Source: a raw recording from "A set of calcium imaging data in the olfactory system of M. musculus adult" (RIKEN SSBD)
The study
The authors use in vivo two-photon GCaMP imaging (Olympus FV1000) of the adult mouse olfactory system, from sensory neurons to mitral/tufted (M/T) cells, to compare activity during nasal airflow with activity during odors at several dilutions.

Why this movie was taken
It is one of a series of odor trials; the file name suggests Figure S4A-B. A living, tracheotomized mouse is imaged in the olfactory bulb; the signal is GCaMP3 in M/T cells (dendrites in glomeruli, inferred). Odor: eugenol 1:1000 (dilution inferred from the file name), with artificial sniffing, one cycle per 0.6 s (inferred). Stimulus times are not recorded; onset near 55 s is inferred from other trials. Both panels show the same 509 x 509 µm field. Left: fluorescence (gray). Right: dF/F against the 48-53 s mean; black no change, red to yellow to white increase, blue to cyan decrease. 88 frames, 0.429 s apart, 3-frame running mean, 39.9-77.3 s of an 81 s recording. No motion or bleaching correction; detector offset not subtracted. Single sniffs are not resolved; fast flicker or banding may be aliasing. Not selected for content; may be uneventful.

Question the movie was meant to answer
Does M/T cell fluorescence change around the inferred odor time, and if so where, when and in which direction?

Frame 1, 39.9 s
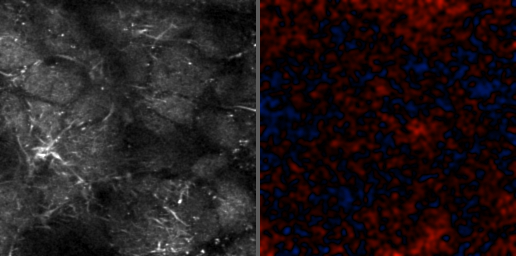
The field is the glomerular layer of a living mouse's olfactory bulb, where axons of sensory neurons expressing the same odorant receptor converge on a glomerulus and release glutamate onto the dendritic tufts of its mitral and tufted (M/T) cells. GCaMP3 in the M/T cells brightens when calcium enters during synaptic drive and spiking. Local interneurons, unlabelled here, inhibit both the sensory terminals and the M/T dendrites, so an odor can raise calcium in some glomeruli and lower it in others. The tufts probably form the rounded patches of finely textured neuropil, up to about 120 µm across, with darker gaps that would hold juxtaglomerular cells and vessels. The brighter threads and the star-like convergence of processes are probably dendrites of strongly labelled cells.

Because the mouse is tracheotomized, artificial sniffing sets nasal airflow, which in other work can itself drive the bulb through mechanosensitive sensory neurons. The trial asks what eugenol adds to that background.

About 15 s before the inferred odor, the M/T cells are near baseline: dF/F is a weak mixture of rises and falls that mostly ignores glomerular outlines. Slightly higher patches along one edge and in the lower glomerular region could be spontaneous activity, slow drift or small movement.

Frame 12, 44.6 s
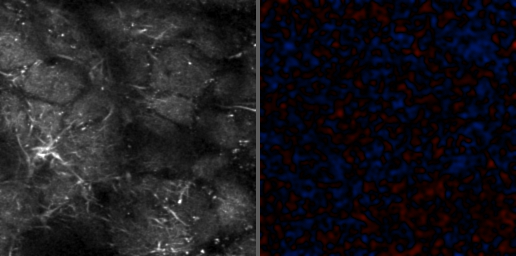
The M/T cells stay near baseline, with only weak, shifting calcium fluctuations and no sustained glomerular response. The elevated patches seen at the start have largely faded within about a second, which makes slow drift a poor explanation for them; brief spontaneous activity, airflow-driven input or small tissue movement remain possible. Near 42.5 s a dim patch of neuropil beside the large upper glomerulus rises slightly, along with part of the lower glomerular region, and both fade by about 44 s. Since the running mean shares data between neighbouring frames, such short rises are hard to separate from noise.

One dim patch near the upper corner stays slightly low from 40.8 s onward. That need not be inhibition: the reference is the later 48-53 s mean, so these dendrites may simply brighten by then, or the focus may shift. The dendrites and tuft outlines hold their positions, so any movement is small.

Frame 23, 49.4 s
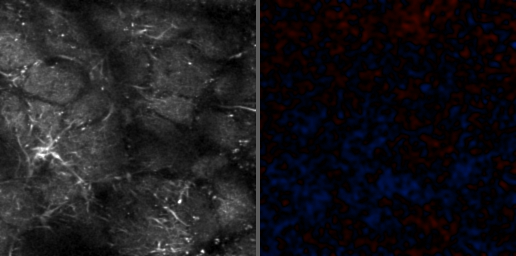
Individual glomeruli now show weak calcium fluctuations of their own before the inferred odor, so the M/T network is not silent, though none switches to a sustained response. The small, bright glomerulus below the large upper one rises around 46.3-46.8 s and is back near baseline by 47.6 s; a bright glomerulus at the opposite edge dips at about the same time. Rises and dips that roughly follow tuft outlines suggest local changes in synaptic drive, from spontaneous or airflow-driven input with inhibition, although slight focus shifts could mimic them.

Neuropil around the bright dendrites near the upper edge rises by 45.5 s, stays elevated to 47.6 s, then weakens. The low upper-corner patch returns near baseline by 47.6-48.5 s, supporting the earlier view that it was low only relative to a later, brighter state.

The calmer map from 48.5 s, including the faint low areas in the lower field, is partly built in: these frames help define the reference.

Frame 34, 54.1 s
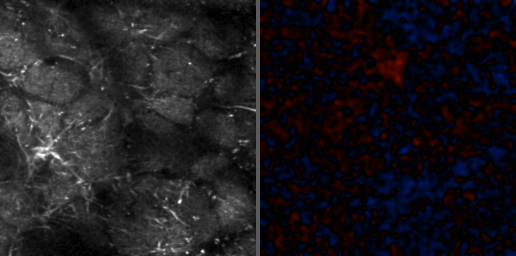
The M/T cells remain in their fluctuating pre-odor state, with short calcium rises appearing in different glomeruli in turn rather than together. The upper part of the lower glomerular region goes from slightly low to slightly high by 50.2 s and is low again by 52.4 s. The small bright glomerulus below the large upper one, which also rose near 46.5 s, rises again at 51.1 s and is back to or just below baseline by 51.9 s. Such recurrence within one tuft favours intermittent local drive, spontaneous or airflow-linked, over random noise.

At 54.1 s the dim neuropil beside the large upper glomerulus shows the strongest rise of this interval, absent at 53.2 s. It stops sharply at its neighbour's border, as expected if one glomerulus's dendrites share an input. Because the odor time is only inferred, this could be an early response, but another spontaneous rise is equally plausible; whether it persists or spreads will help separate them.

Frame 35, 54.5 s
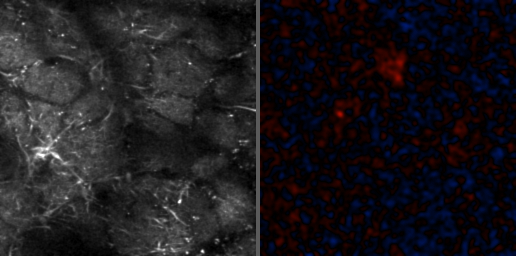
The M/T dendrites in the dim glomerulus beside the large upper one keep their raised calcium and probably gain a little more, while the large neighbour stays near baseline. The rise still ends at their shared border and is slightly stronger toward that side. Neighbouring frames share data, so persistence over 0.43 s is partly built in; the slight strengthening, however, suggests that the newest data are above those they replaced, making a one-frame blip less likely. Continued excitation of one tuft, from sensory terminals or local circuits, would fit, since tissue movement should also disturb the neighbour.

A compact spot also rises in the neuropil between the bright glomerulus on the other side of the field and the star-like dendrites, perhaps one dendritic branch or juxtaglomerular process. Weak patches elsewhere, including the slightly low lower field, remain within the usual flicker. Onset of an eugenol response and spontaneous activity both remain possible.

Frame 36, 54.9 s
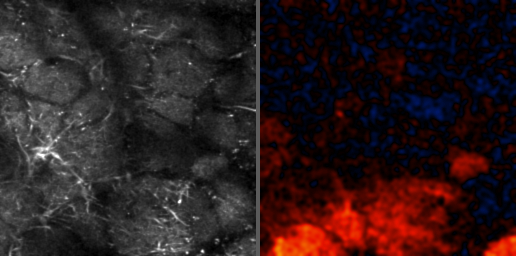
Several glomeruli in the lower field are now strongly activated together, the first change clearly larger than the background flicker and probably the onset of the eugenol response. M/T calcium rises across the large lower glomerulus, its smaller neighbour and a rounded, dimly resting patch at the lower edge, where relative change is greatest partly because baseline is low. A thin dendrite-like process above the smaller neighbour rises too. A small isolated glomerulus lights up while the adjacent bright one stays flat or slightly low; such selectivity fits odorant-receptor-specific sensory drive better than movement. The stronger response lower down could partly reflect scan timing, if onset fell mid-frame and later lines caught more of it.

The dim glomerulus that rose at 54.1-54.5 s is fading, so that rise was more likely spontaneous than an early odor response. The small bright glomerulus below the large upper one dips slightly, possibly early lateral inhibition, but still too weak to call.

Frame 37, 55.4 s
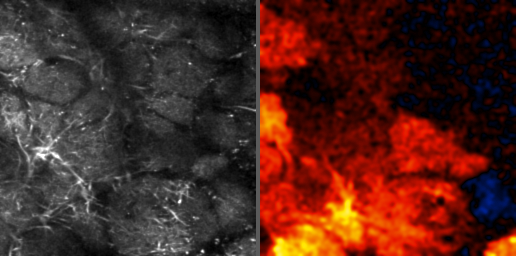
Eugenol probably now drives a broad but selective set of glomeruli. M/T calcium climbs further in the lower field and appears in two glomeruli along the edge beyond the star-like dendrites and in dim neuropil above the large lower glomerulus. The smaller lower glomerulus rises strongly, and calcium is also raised along the dendrite running from it toward the star, weakening with distance, as expected if synaptic drive is strongest in the tuft. The apparent upward spread may reflect scan timing and the running mean rather than later recruitment: in two repeat eugenol trials of this field, the edge glomerulus rises in the same frame as the lower field.

The large oval glomerulus near the star side and much of the far upper field stay near baseline, which argues against whole-field movement. The bright glomerulus beside the large lower one falls clearly below baseline within its outline. Its M/T cells may be inhibited by interneurons, or its sensory axons may release less glutamate; in other work M/T suppression was nearly always accompanied by reduced glutamate (PMC8059884). The earlier dip in the small bright glomerulus below the large upper one has largely gone, weakening my suggestion of inhibition there.

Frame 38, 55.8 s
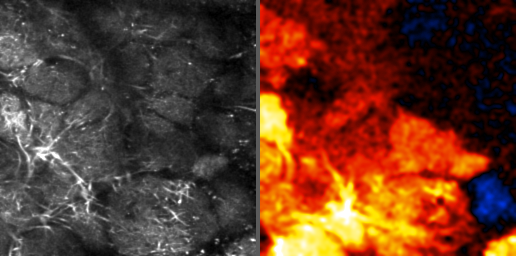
Eugenol-driven excitation is still building in the M/T cells that were already responding. Calcium climbs most in the edge glomerulus beyond the star-like dendrites, and the small lower glomerulus and the dim lower-edge patch rise further still. Processes leaving the edge glomerulus brighten with it, as does the dendrite above the small lower tuft, so calcium is rising along connected dendrites, through spread of depolarization or separate inputs. The steady climb need not mean growing sensory drive: slow GCaMP3 kinetics and the running mean would both turn an abrupt onset into a ramp.

A band of neuropil below the large oval glomerulus rises modestly, perhaps a weaker input or out-of-focus dendrites. The oval glomerulus itself stays near baseline.

The suppressed glomerulus stays low while adjacent tufts strengthen, which favours sustained inhibition or loss of tonic drive over a flicker. It is clearly brighter at rest than the small isolated glomerulus just above it, which is excited, so the two neighbours respond in opposite directions. A faint dip near the upper-edge dendrites is too weak to call.

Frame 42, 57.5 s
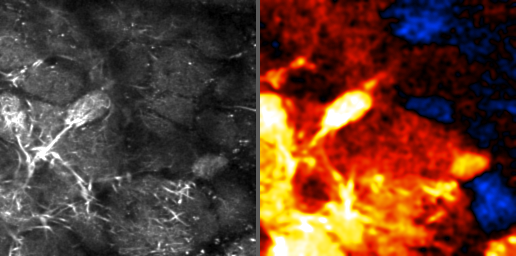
Eugenol's first broad excitation is giving way to a more contrasted pattern as one glomerulus joins late. The small oval tuft between the large oval glomerulus and the star-like dendrites rises steeply from 55.8 to 56.7 s, then more slowly. The dendrite linking it to the star brightens with it, so this tuft and some of the star's processes probably belong to the same M/T cells. The modest band I noted at 55.8 s was this tuft's onset, not out-of-focus dendrites. It reaches half its peak about 0.75 s after the edge glomerulus, which is scanned on nearly the same lines, so the lag is not a scan effect. Slower sensory recruitment or early inhibition could cause it; in other work glutamate input to some glomeruli builds up slowly over successive inhalations (PMC8059884).

The edge glomerulus stays strongly active. The far upper glomerulus on that side peaks near +38% at 56.2 s and is almost back to baseline by 57.5 s, while the large lower glomerulus and the neuropil above it only weaken, so adaptation or recruited inhibition differs between glomeruli. The suppressed glomerulus stays low, neuropil near the upper-edge dendrites deepens, and the small bright glomerulus below the large upper one falls below baseline from 56.7 s, reviving the inhibition idea there.

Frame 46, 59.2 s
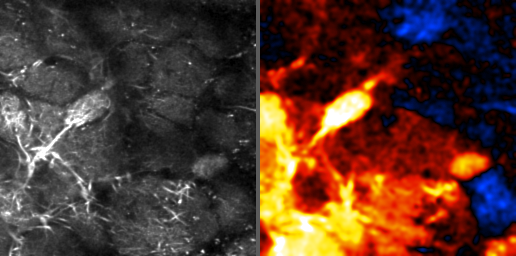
Eugenol's weaker excitation is fading while a few M/T tufts hold their calcium high, so the response is becoming more concentrated. The late-joining oval tuft still looks near its peak, although the top of the display scale could hide small changes. The narrow process and faint fan of neuropil beyond its far end stay raised as surrounding neuropil weakens, perhaps because they share its input or belong to its cells.

The large lower glomerulus, the dim neuropil above it and the small isolated glomerulus all decline gradually, and the edge glomerulus has begun to weaken. Sensory adaptation, growing inhibition or a falling odor level could each explain this; the frames cannot separate them.

The suppressed glomerulus and upper-edge neuropil remain low. Around the small bright glomerulus below the large upper one, the dip becomes shallower but spreads toward the oval tuft, while the large upper glomerulus slips toward baseline. Spreading lateral inhibition is possible, but drift or loss of out-of-focus signal could also contribute.

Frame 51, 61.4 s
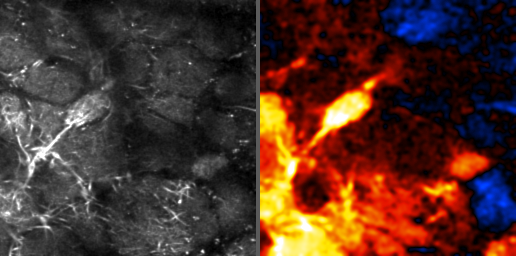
Eugenol excitation keeps ebbing slowly, and the late-joining oval tuft has now passed its peak: from about 60.1 s its strongest signal shrinks toward the end nearest the star-like dendrites, while the rest of the tuft stays well above baseline. Denser labelled dendrite at that end, or uneven input across the tuft, could explain this. The small isolated glomerulus weakens, and neuropil above the large lower glomerulus approaches baseline. GCaMP3 decays within about a second after brief firing (half-decay near 0.2 s in cortical slices, PMC3465963), so this slow decline suggests drive that is dwindling rather than abruptly removed. The tuft at the far end of the star and the bright process beside it hold on best, scarcely changing while the smaller lower tuft loses over a quarter of its rise, so M/T groups differ in how long they respond.

Suppression is separating too. The shallow dip around the small bright glomerulus below the large upper one nearly vanishes by 61.4 s, which argues against steady drift there. The suppressed glomerulus and upper-edge neuropil stay low as neighbouring excitation falls, so any inhibition is not simply tracking nearby M/T activity; reduced tonic input remains possible.

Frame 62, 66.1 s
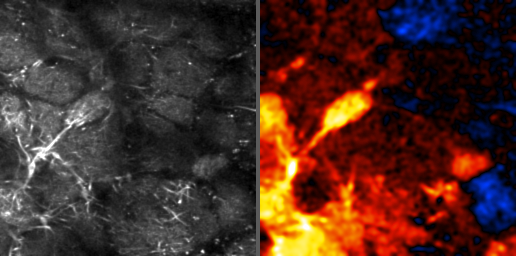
Eugenol excitation has settled into a slowly fading plateau about 11 s after onset, with no abrupt offset. The late-joining oval tuft loses calcium gradually along its length, though the end nearest the star still leads, while the edge glomerulus and lower-edge tufts fade less. Persistent drive, from lingering odor or prolonged sensory and local excitatory activity, fits better than GCaMP3 decay alone. The small isolated glomerulus weakens only slightly, so its decline has slowed.

A round tuft below the star stays near baseline although strongly active tufts surround it, further support for glomerulus-specific input over spilled light or movement.

The small bright glomerulus below the large upper one dips again from 62.3 s, holds low to 65.3 s within a sharp lower border, then partly recovers by 66.1 s. This waxing and waning suggests intermittent inhibition or fluctuating tonic input. The suppressed glomerulus and upper-edge neuropil remain steadily low, so suppression also differs between M/T groups.

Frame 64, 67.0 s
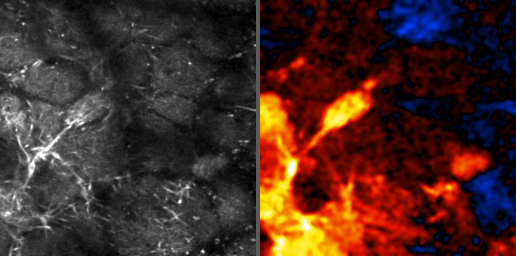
The M/T network stays on its slowly fading plateau about 12 s after onset, with no new glomerulus recruited. The late-joining oval tuft, the edge glomerulus and the lower-edge tufts hold nearly constant calcium, and the small isolated glomerulus weakens only slightly. Such stability over 0.9 s still fits continuing drive better than GCaMP3 decay.

The suppressed glomerulus moves slightly toward baseline by 67.0 s while its boundary with the excited neighbour stays sharp. Its inhibition may be easing or its tonic input returning, but one small step cannot establish recovery. The upper-edge neuropil stays low, so there is no general release from suppression.

In the large lower glomerulus, a cluster of strongly labelled dendrites stays well above the weakly raised neuropil around it. These branches may belong to M/T cells with more persistent calcium, although the small dips beside them mean slight displacement of thin, bright processes could contribute.

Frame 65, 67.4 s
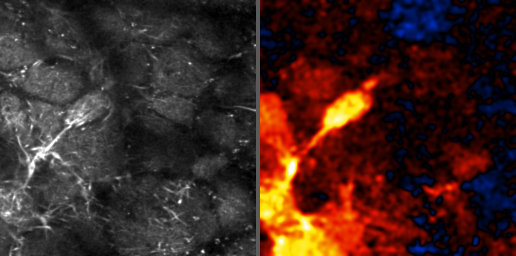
Eugenol drive has probably just ended or dropped sharply, about 12 s after onset. M/T calcium falls within one frame in several separate responders: the small isolated glomerulus loses over half its rise, and the edge glomerulus and much of the large lower one weaken clearly. Because the running mean spreads any step over three frames, the true fall is probably steeper. The simultaneous loss contrasts with the slow plateau and suggests a shared cause, such as withdrawal of sensory input, although a focus shift could contribute.

The large oval glomerulus, only about 10% above baseline late in the response, rises to about 18% across its outline. Release from inhibition is a plausible cause, and its rise argues against a uniform signal loss. The suppressed glomerulus moves further toward baseline, and the upper-edge low shrinks by nearly half.

The late-joining oval tuft does not join the fall: its calcium turns upward after its long decline, from about 74 to 83% above baseline. A brief lifting of inhibition, or excitation triggered by the change at odor offset, could produce this. Its dendrite and the lower-edge tufts stay strongly raised, perhaps through persistent firing or slower calcium clearance.

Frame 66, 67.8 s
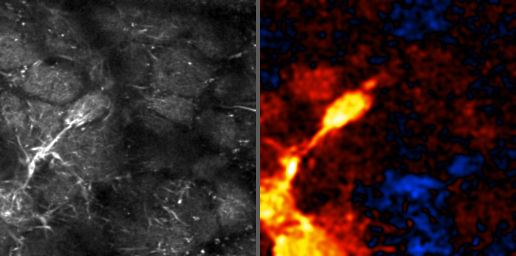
The sharp fall in drive continues, and the M/T groups now diverge: some drop below their pre-odor calcium level while others stay strongly active. The edge glomerulus loses most of its remaining rise, and the dendrite above the smaller lower tuft fades with its surrounding neuropil. The small isolated glomerulus and the upper part of the large lower one swing from raised to below baseline. Inhibition outlasting excitation, hyperpolarization after firing, or loss of tonic airflow-driven input could produce this undershoot.

The suppressed glomerulus moves the other way, to slightly above baseline, the upper-edge low weakens, and the large oval glomerulus stays raised. These opposite changes strengthen the case for odor withdrawal with release from suppression, and make a simple focus shift less likely.

The late-joining oval tuft gains slightly more calcium while other responders lose it, so its upturn is more than a one-frame blip; brief disinhibition or an offset-triggered excitation remains possible. Its dendrite and the brightest lower-edge tufts change little. A thin process beside the star also stays raised as the edge neuropil around it falls, so it probably belongs to these persistently active cells.

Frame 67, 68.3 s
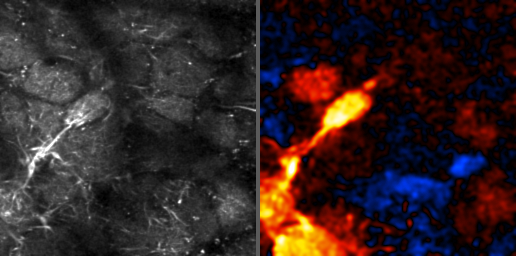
Sensory drive probably keeps collapsing, and the M/T cells show a wider rebound pattern in which earlier responders undershoot while suppressed tufts and the barely responding large oval glomerulus rise. The edge glomerulus goes from weakly raised to below baseline within its own neuropil, the small isolated glomerulus sinks further, and the low spreads in the upper part of the large lower one. Lingering inhibition, hyperpolarization after firing, or lost tonic input could each explain this.

The large oval glomerulus next to the edge tuft strengthens to about 27% above baseline and fills its outline sharply. The formerly suppressed glomerulus rises clearly above baseline, and the upper-edge low is gone. Disinhibition fits all three, and opposite changes in adjacent glomeruli are hard to produce with a uniform focus shift.

The late-joining oval tuft still does not decline; it reaches about 90% above baseline, up from about 74% just before the fall, and the same brief offset rise appears in two repeat eugenol trials of this field. Its cells may be released from inhibition or excited at odor offset. The tuft at the far end of the star instead dims by about a fifth, so persistent groups no longer behave alike. The running mean still smooths these steps.

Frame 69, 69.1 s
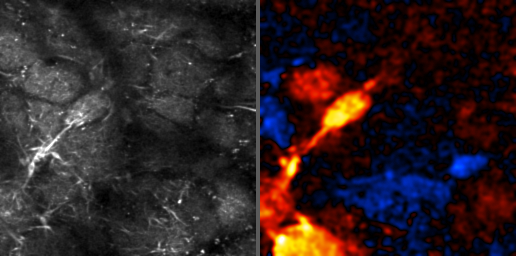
The most persistent M/T groups are now losing calcium too, at different rates. The tuft at the far end of the star falls steadily and clearly by 69.1 s, while the late-joining oval tuft and its dendrite decline more modestly and the lower-edge patch barely changes. In other work most adult mitral cells send one apical tuft to one glomerulus, so the two tufts probably belong to different cells despite the bright process between them. The faster fall fits calcium and GCaMP3 decay after input ends; the slower ones suggest lingering sensory release or continued firing.

The edge glomerulus sinks further below baseline, and a shallow low spreads from the upper part of the large lower glomerulus toward the star. The small isolated glomerulus stays about equally low, so its undershoot may have reached its floor. The large oval glomerulus and the formerly suppressed one remain raised but no longer climb, so any release from inhibition has probably levelled off.

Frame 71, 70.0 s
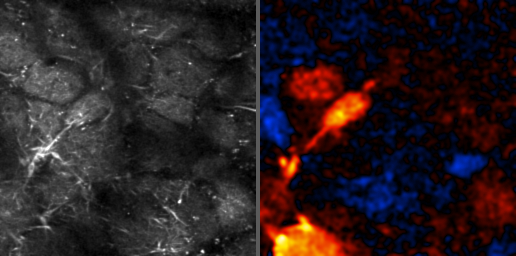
The last strongly active M/T groups are now winding down, while some early undershoots begin to recover. The late-joining oval tuft loses calcium across its whole area, fastest away from the end nearest the star, and its dendrite fades with it. This steady fall suggests that residual sensory release or firing is running out. The tuft at the far end of the star drops to only weakly raised, yet a short forked process beside it stays high; thicker dendrites may clear calcium more slowly. The lower-edge patch dims only slightly.

The low in the large lower glomerulus shrinks and becomes shallower, and the small isolated glomerulus moves a little toward baseline, so lingering inhibition or hyperpolarization is probably easing there. The edge glomerulus stays low. The large oval and formerly suppressed glomeruli remain raised, so their rebound outlasts this recovery. Much of the far upper field slips faintly below baseline, too diffusely to separate reduced tonic input from drift.

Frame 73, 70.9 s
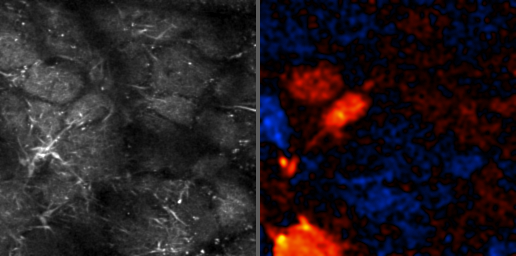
The remaining strongly active M/T groups are now losing calcium together, including the lower-edge patch, whose decline had lagged behind the others and which now loses about a third of its signal. The late-joining oval tuft drops steadily over both frames, leaving only a small strong core, and its dendrite fades toward background. Whatever sustained these cells, residual sensory release or continued firing, is probably running out, with slow calcium clearance stretching the tail. The two arms of the forked process beside the star fall unequally, the longer one faster, so dendrite thickness or separate cells could set their rates.

Both kinds of rebound are also relaxing in places. The small isolated glomerulus recovers about half of its remaining undershoot, so its inhibition or after-hyperpolarization is probably lifting, and the formerly suppressed glomerulus loses much of its rise, as expected if disinhibition was transient. The large oval glomerulus weakens only slightly, while the edge glomerulus and the upper part of the large lower one stay low, so recovery is glomerulus-specific.

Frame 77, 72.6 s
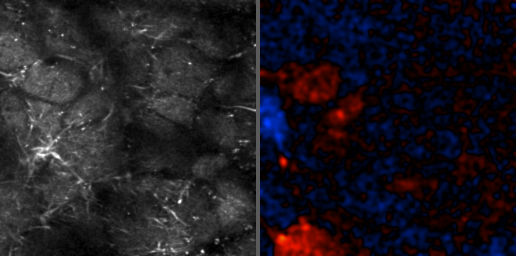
The last eugenol-responsive M/T groups are now close to rest, roughly 5 s after drive first fell. The late-joining oval tuft loses calcium in every frame, most quickly from about 71.7 s, leaving a weak outline and a small core. Its dendrite toward the star is lost in the background by about 71.7 s. The lower-edge patch falls over the same interval but stays the most strongly raised. Sustained input or firing has probably largely stopped, with calcium clearance and GCaMP3 decay shaping the tail.

Beside the star, the longer arm of the forked process nearly vanishes while the short one persists, so the two clear calcium at different rates.

The undershoot in the large lower glomerulus breaks up, consistent with fading inhibition or after-hyperpolarization, but the edge glomerulus stays low. The large oval glomerulus loses over half of its rise by 72.1 s, as expected if its disinhibition or offset drive is ending; the slight upturn at 72.6 s is too small to show renewed drive.

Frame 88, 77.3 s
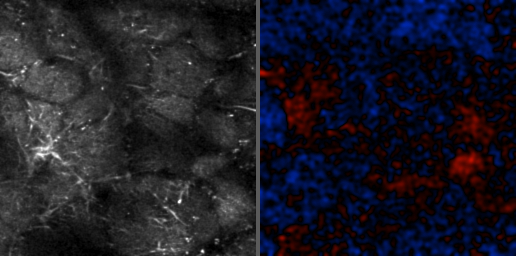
The M/T network has largely returned to its fluctuating pre-odor state about 10 s after eugenol drive first fell. The short arm beside the star fades by about 74.3 s, the late-joining oval tuft reaches baseline by about 76 s, and the lower-edge patch dwindles to a few weak spots. Such a long tail probably reflects lingering input or firing as well as calcium clearance. The large oval glomerulus loses most of what remained of its rise between 73.4 and 75.2 s, so whatever raised it, disinhibition or offset drive, has mostly ended.

Local fluctuations reappear: the small isolated glomerulus rises at 74.3, 75.6 and most strongly at 77.3 s, while the small bright one below the large upper glomerulus dips around 73.4-74.3 s and again near 76.0 s. At 77.3 s dendrite-rich neuropil above the star also rises, probably from spontaneous or airflow-driven input. The edge glomerulus remains low but shallower by then, perhaps as inhibition lifts. The diffuse upper-field low persists and a similar shallow low now covers tufts around the star; bleaching, drift or reduced tonic input could explain it.

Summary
In the mouse olfactory bulb, sensory axons excite M/T tufts within glomeruli while interneurons inhibit terminals and dendrites; GCaMP3 reports the resulting M/T calcium. Until about 54 s, glomeruli showed only weak, shifting fluctuations, possibly spontaneous or airflow-driven. At 54.9 s several lower-field glomeruli rose together, probably the eugenol onset, and the edge tufts followed by 55.4 s, a delay explained by scan timing. One glomerulus beside the large lower one fell from 55.4 s, and an upper-edge region deepened by 57.5 s. The small oval tuft joined about 0.75 s late, together with its dendrite toward the star, while the far upper edge glomerulus responded only briefly. Excitation then ebbed to a slow plateau. Around 67.4 s drive probably ended: the edge, small isolated and large lower glomeruli fell, then undershot, while the suppressed glomerulus and the barely responding large oval one rose above baseline. The oval tuft also rose briefly, from about 74 to 90%, peaking at 68.3 s, before decaying to baseline by about 76 s; the lower-edge patch faded last. By 77.3 s weak local fluctuations dominated again, although the edge glomerulus was still low.

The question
Yes: M/T fluorescence changes clearly at the inferred odor time, in both directions and glomerulus by glomerulus. Increases begin at 54.9-55.4 s in the lower field and edge, and the oval tuft follows at 55.8-57.5 s. Decreases occupy the glomerulus beside the large lower one and the upper-edge region. From 67.4 s many responses fall, and several reverse by 68.3 s. Tissue displacement stays well under a micrometre, and opposite changes in neighbours argue against a focus shift. Two repeat eugenol trials of the same field show the same onset frame, late oval tuft, suppressed regions and offset reversals, so the pattern is locked to the trial. Where and in which direction are answered clearly; when, only to about half a second. Attribution to eugenol remains partial, because stimulus times are unrecorded and no air-only trial is available.

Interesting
1. The oval tuft starts late, rises again at apparent odor offset and takes several seconds to decay, in all three trials. Slow sensory recruitment, inhibition that lifts at offset, or persistent local excitation could explain this; in other work glutamate input to glomeruli can build up slowly and outlast the odor (PMC8059884). The timing is fairly certain, though smoothing blurs it; the cause is not. Imaging sensory terminals or glutamate release in the same glomerulus, with an odor-concentration sensor, would separate input from M/T persistence.

2. After 67.4 s, excited glomeruli undershoot while the large oval glomerulus, at most about 10% above baseline during the odor, rises to about 27%. Lingering inhibition and disinhibition are plausible, as is offset-driven excitation, known from juxtaglomerular neurons (PMC3578271). I am confident of the opposite signs, which recur in both repeats, but not of the mechanism. Air blanks and different odor durations, then locally blocking GABA receptors, would test it.

3. The suppressed glomerulus and upper-edge region stay low as excitation ebbs, whereas the small bright glomerulus dips weakly and intermittently. Suppression could mean interneuron inhibition or lost tonic airflow drive; other work found M/T suppression nearly always accompanied by reduced glutamate (PMC8059884). I am moderately sure the time courses differ. Stopping airflow without odor, and imaging sensory terminals, would distinguish these.

